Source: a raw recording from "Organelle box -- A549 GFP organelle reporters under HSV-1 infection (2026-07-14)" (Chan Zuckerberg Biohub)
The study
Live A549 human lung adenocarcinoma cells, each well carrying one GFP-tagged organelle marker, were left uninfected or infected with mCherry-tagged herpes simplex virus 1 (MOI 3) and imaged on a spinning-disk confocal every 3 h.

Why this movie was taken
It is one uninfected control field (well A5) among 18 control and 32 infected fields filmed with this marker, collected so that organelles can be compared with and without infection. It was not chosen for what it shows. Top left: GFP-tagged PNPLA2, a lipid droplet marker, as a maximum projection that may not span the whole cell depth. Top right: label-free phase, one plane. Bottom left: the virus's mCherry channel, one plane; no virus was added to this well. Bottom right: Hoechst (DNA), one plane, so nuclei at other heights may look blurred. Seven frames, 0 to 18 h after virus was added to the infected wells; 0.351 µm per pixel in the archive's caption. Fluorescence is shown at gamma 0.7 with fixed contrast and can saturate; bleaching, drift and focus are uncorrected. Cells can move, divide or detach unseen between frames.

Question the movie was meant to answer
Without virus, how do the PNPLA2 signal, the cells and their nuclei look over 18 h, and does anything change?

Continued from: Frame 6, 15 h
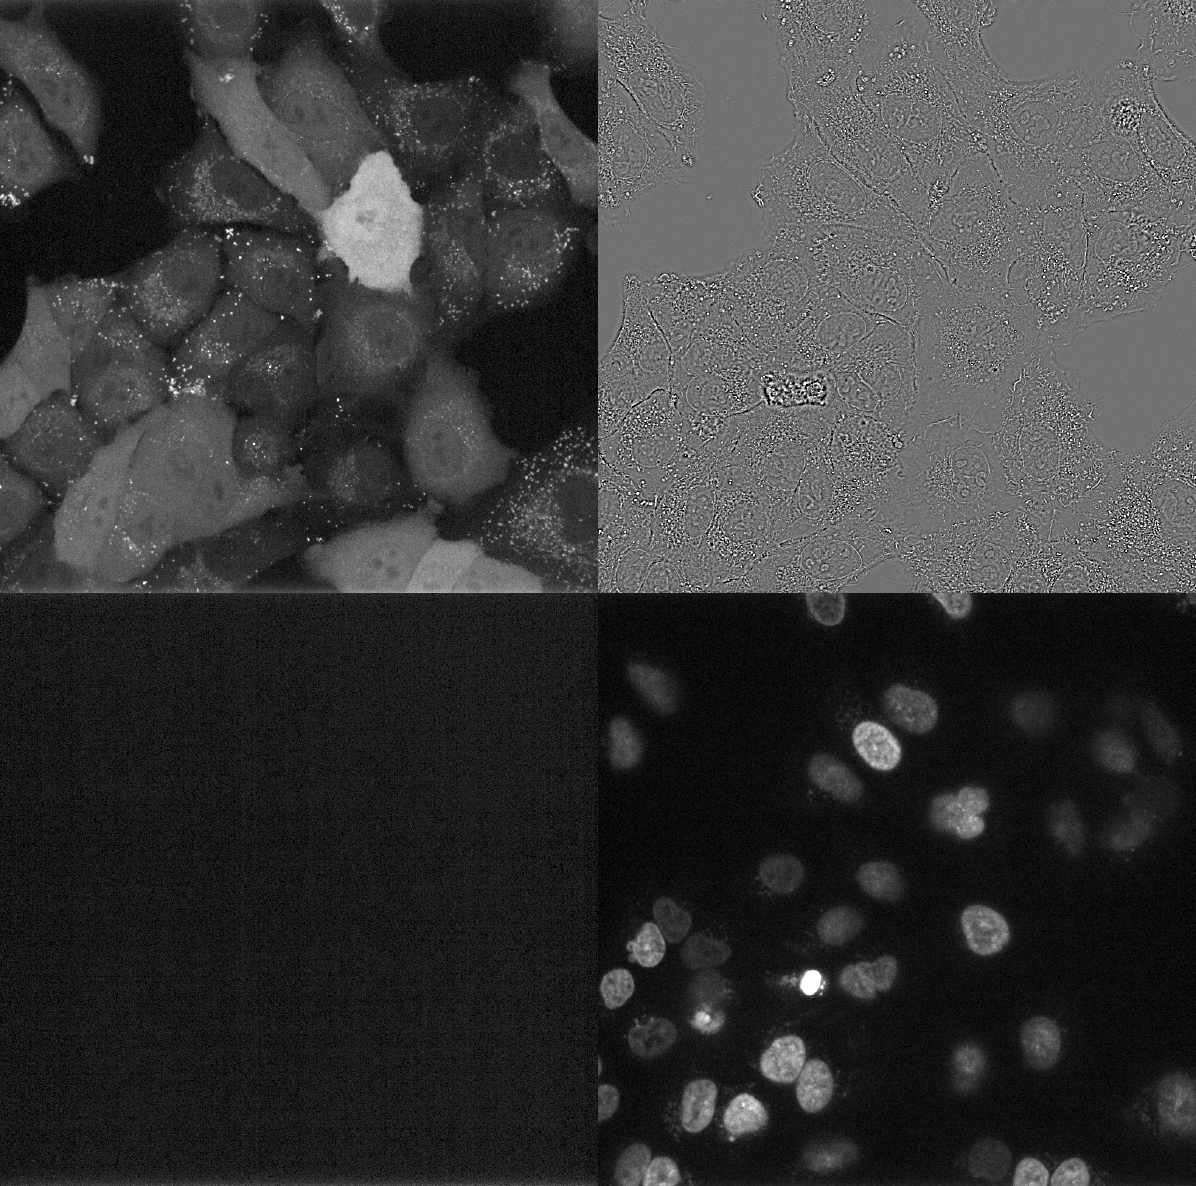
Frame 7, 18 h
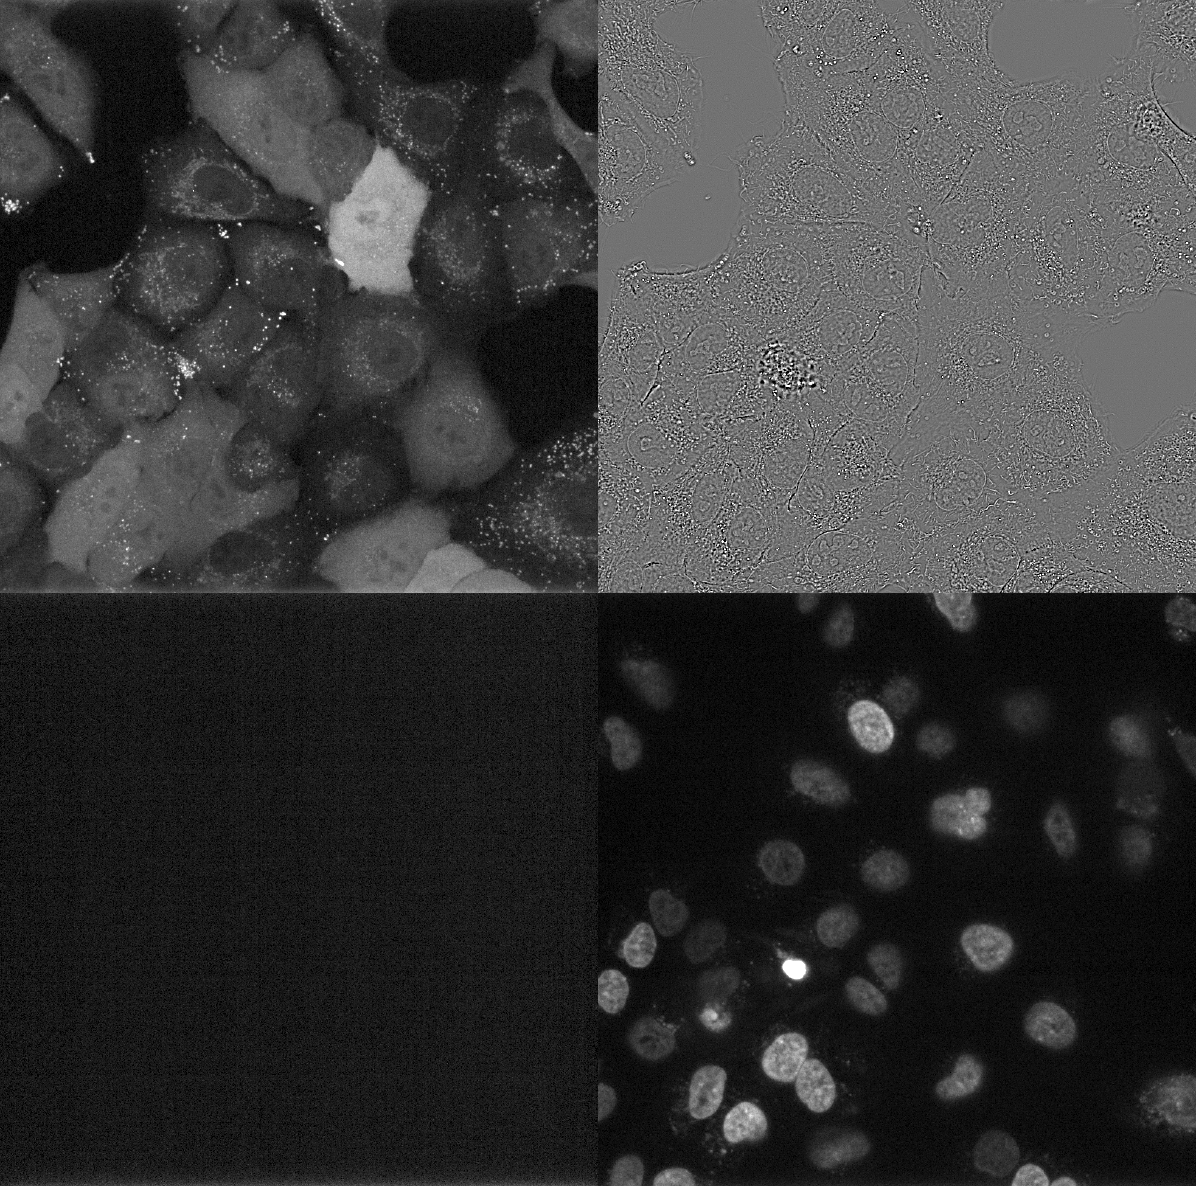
Cells are still dividing at 18 h. In the upper island, a cell with one large interphase nucleus at 15 h has apparently divided unseen: two smaller, dimmer nuclei now lie in two compact cells that keep its smooth, diffuse PNPLA2. A punctate cell at the island's top edge has probably divided too. Beside the corpse, the two abutting nuclei have separated, which argues against one lobed nucleus. No clear border runs between them, and the small cell below still shows puncta and granules without a visible nucleus, so a binucleate cell with an anucleate sister remains possible.

The dying cell's DNA is still a single saturating mass, but its granular body has loosened from a bar into a broader patch. Breakdown, engulfment or release from squeezing neighbours would each fit. The compact DNA mass beside the metaphase daughter's nucleus also persists, and both granular bodies on the right remain, so dead material is cleared slowly here, if at all.

Both PNPLA2 pools persist, but the punctate pool has declined field-wide: bright puncta fall from about 26 to 10 per 1,000 µm² of cell between 0 and 18 h, and their contrast over the diffuse pool drops by about a third. The mCherry channel stays blank. Over 18 h, this control therefore shows growth, sporadic death, strong cell-to-cell variation and fading puncta without virus. The brightest cell's lobed nucleus also persists, so an odd nuclear shape here is not evidence of infection.

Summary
A549 cells store triglyceride in droplets, and PNPLA2 starts its breakdown. The tagged lipase occupied a diffuse cytoplasmic pool and small, probably droplet-associated puncta throughout. Their balance differed between neighbours, and marker position does not measure lipolysis. Across the field the punctate pool weakened, most strongly between 0 and 3 h.

The population grew by repeated division. A prometaphase cell at 0 h had probably become two cells by 3 h, and a metaphase cell at 6 h had probably divided by 9 h. Other pairs appeared at 9, 12 and 18 h, their mitoses falling between frames. Puncta were present in mitosis and in many daughters, so droplets were probably shared out with the cytoplasm. Spreading cells closed many gaps within the islands.

Death was sporadic and its remains lingered. An apoptotic-looking cell (0–3 h) was reduced to a DNA spot and granular clump by 6 h, possibly engulfed by its neighbour. A second granular body lost its DNA spot after 0 h but stayed to 18 h. A cell with a notched nucleus at 9 h had become a pyknotic-looking corpse at 12 h, still present at 18 h, and a nearby daughter cell carried a compact DNA mass from 12 h.

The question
The movie answers this largely for its own field. From 0 to 18 h the population expands and stays mostly healthy: cells cover 52% of the field at first and 78% at the end, and visible nuclei rise from roughly 30 to the mid-40s, though migration and focus affect that count. Interphase nuclei stay mostly oval, with mitosis clearest at 0 and 6 h and a compact dead nucleus from 12 h. PNPLA2 keeps both pools, but bright puncta fall from about 26 to 10 per 1,000 µm² of cell and lose about a third of their contrast over the diffuse pool. Three other uninfected fields show the same trend, one of them from this well. An infected field also loses punctate contrast while its cells shrink back, so fading puncta alone do not report infection. The puncta do not broaden, which argues against blur, but bleaching or cell flattening could contribute, so droplet loss is not proven. The mCherry channel stays blank, as expected. Three-hour spacing hides most divisions and the routes of death.

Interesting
1. From 6 h, regions with strong diffuse PNPLA2 tend to hold fewer puncta, and an upper-island pair at 18 h kept its parent's smooth pattern. Extra lipase reduces droplet number and size in other cells (PMC3669214), or bright cytoplasm may hide puncta. The link is moderate here, absent at 0 h, and weak, absent or reversed in three other control fields, so confidence that it is general is low. Test: neutral-lipid dye with wild-type and catalytically dead PNPLA2, which still reaches droplets (PMC7316345).

2. The brightest cell keeps a lobed nucleus from 3 to 18 h without visibly dividing while neighbours multiply. It could be polyploid, arrested or merely slow-cycling. The shape is fairly certain, the cause is not. Test: DNA-content measurement with lamin and cell-cycle reporters, across expression levels.

3. Fine Hoechst-positive specks surround several nuclei in living cells throughout, and also in other uninfected fields. Dye in lysosomes, mitochondrial DNA, engulfed fragments or mycoplasma could each explain them. Their presence is fairly certain, their identity unknown. Test: mycoplasma PCR, then co-labelling with lysosomal and mitochondrial markers.

4. At 15 and 18 h a small punctate cell without a visible nucleus sits beside two close nuclei that lie where one large cell had been. A misplaced cleavage could leave one cell with both nuclei and one with none. Confidence is low, since its nucleus may lie outside the Hoechst plane. Test: a Hoechst z-stack with a membrane label, filmed every few minutes.

